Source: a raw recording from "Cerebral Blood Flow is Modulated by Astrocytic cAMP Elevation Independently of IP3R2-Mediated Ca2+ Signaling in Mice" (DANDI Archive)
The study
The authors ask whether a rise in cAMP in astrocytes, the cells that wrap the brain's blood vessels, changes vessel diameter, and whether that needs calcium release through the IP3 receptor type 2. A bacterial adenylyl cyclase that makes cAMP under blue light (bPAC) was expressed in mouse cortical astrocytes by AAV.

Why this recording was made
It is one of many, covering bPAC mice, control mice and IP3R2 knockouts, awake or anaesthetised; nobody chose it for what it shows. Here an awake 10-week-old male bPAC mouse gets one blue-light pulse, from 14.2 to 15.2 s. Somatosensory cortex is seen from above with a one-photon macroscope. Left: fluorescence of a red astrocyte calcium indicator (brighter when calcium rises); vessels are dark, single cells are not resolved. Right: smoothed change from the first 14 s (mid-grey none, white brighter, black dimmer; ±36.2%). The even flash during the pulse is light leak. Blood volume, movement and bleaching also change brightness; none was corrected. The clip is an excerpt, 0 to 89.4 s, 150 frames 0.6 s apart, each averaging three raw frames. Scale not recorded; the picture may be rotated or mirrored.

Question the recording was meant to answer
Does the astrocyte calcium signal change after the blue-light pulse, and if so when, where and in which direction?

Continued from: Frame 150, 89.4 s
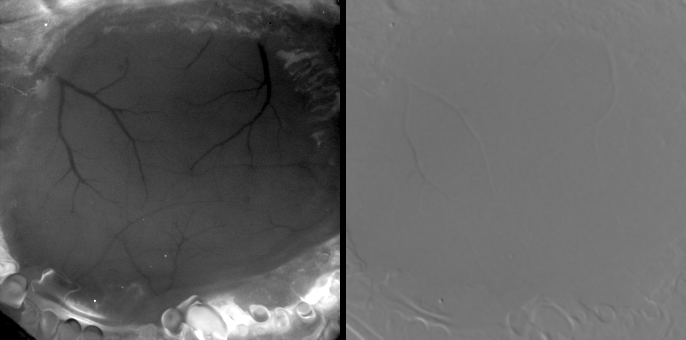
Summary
Astrocytes wrap cortical vessels and can release calcium from internal stores; here blue light should make bPAC produce cAMP inside them, although neither cAMP nor the enzyme's activity is visible. The astrocytes were quiet until the pulse at 14.2–15.2 s, apart from slow swings of about 1%. A raised signal was emerging as the light ended at 15.0 s, outlasted it at 15.6 s and grew across nearly the whole window at once to a peak at 16.8 s, about 38% above baseline around and below the left-hand vessel tree and 23% beyond the right-hand one. It fell together from 17.4 s, to about half by 19.8 s and an eighth by 22.8 s, probably as SERCA and plasma-membrane pumps cleared calcium; a 2–3% excess lingered on the left. A second shared transient, about a third as large, peaked at 43.2 s without light. Three smaller swings of 4–5% (49.2, 52.8 and 62.4 s) may be partly changes in blood volume. The cortex ended a few per cent dim, much of it shared by the surround. The animal shifted at 16.8 s, jumped the other way by 18.6 s and stayed displaced, and moved again slightly at 42 s. One stretch of the left-hand tree probably dilated by about 10% from about 68 s; no general dilation was evident.

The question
Largely answered for this recording: the astrocyte calcium signal very probably rises after the pulse, is above baseline from 15.0–15.6 s, peaks at 16.8 s and is almost back by 22.8 s. The rise fills most of the window, is strongest around and below the left-hand vessel tree, and shows no travelling front. Growth after light-off argues against light leak, and against photoactivation alone, which decays within about a second in R-GECO1 (PMC3586699). In a control mouse of this dataset the same pulse gave leak but no rise afterwards, although that mouse's indicator reported spontaneous surges. Two other awake bPAC mice, and another awake recording from this subject, did rise. This subject also rose under ketamine-xylazine, with a 3 s pulse and no visible movement, so a startle response is unlikely to be the whole cause. A bPAC-dependent cause is therefore favoured, but one control pulse is thin evidence, and nothing here tests IP3R2; the knockout recordings are needed. Exact onset is blurred by the flash.

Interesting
1. The calcium signal fell from 17.4 s, when bPAC was probably still active: in neurons, bPAC-evoked cAMP-gated currents take about 10 s to halve (PMC8522238). cAMP can sensitise IP3 receptors, including type 2, to IP3 (PMC5471599), so release may depend on a brief supply of IP3 or be self-limiting. The fall is clear; its cause is uncertain. Imaging a cAMP sensor alongside calcium, and giving paired pulses to look for refractoriness, would test this.

2. The second transient (42.0–45.6 s) shared the first event's gradient and began as the animal moved slightly. Arousal-linked noradrenaline may drive all of these cells together; startle is known to raise astrocyte calcium without detectable cAMP (PMC6981284). I am fairly confident that this event is calcium, less for the smaller swings. Pupil and movement tracking, α1-blockade, no-light recordings and expression maps would test it.

3. In the smaller swings the pial vessels paled as the tissue brightened and darkened as it dimmed, as they did more weakly before the pulse. Vasomotion hiding and unmasking fluorescence could explain much of them, though focus could contribute. The late local dilation is separate and is not tied to any calcium event seen here. Motion-corrected diameter measurements with labelled plasma, plus a calcium-insensitive reference fluorophore, would separate these.

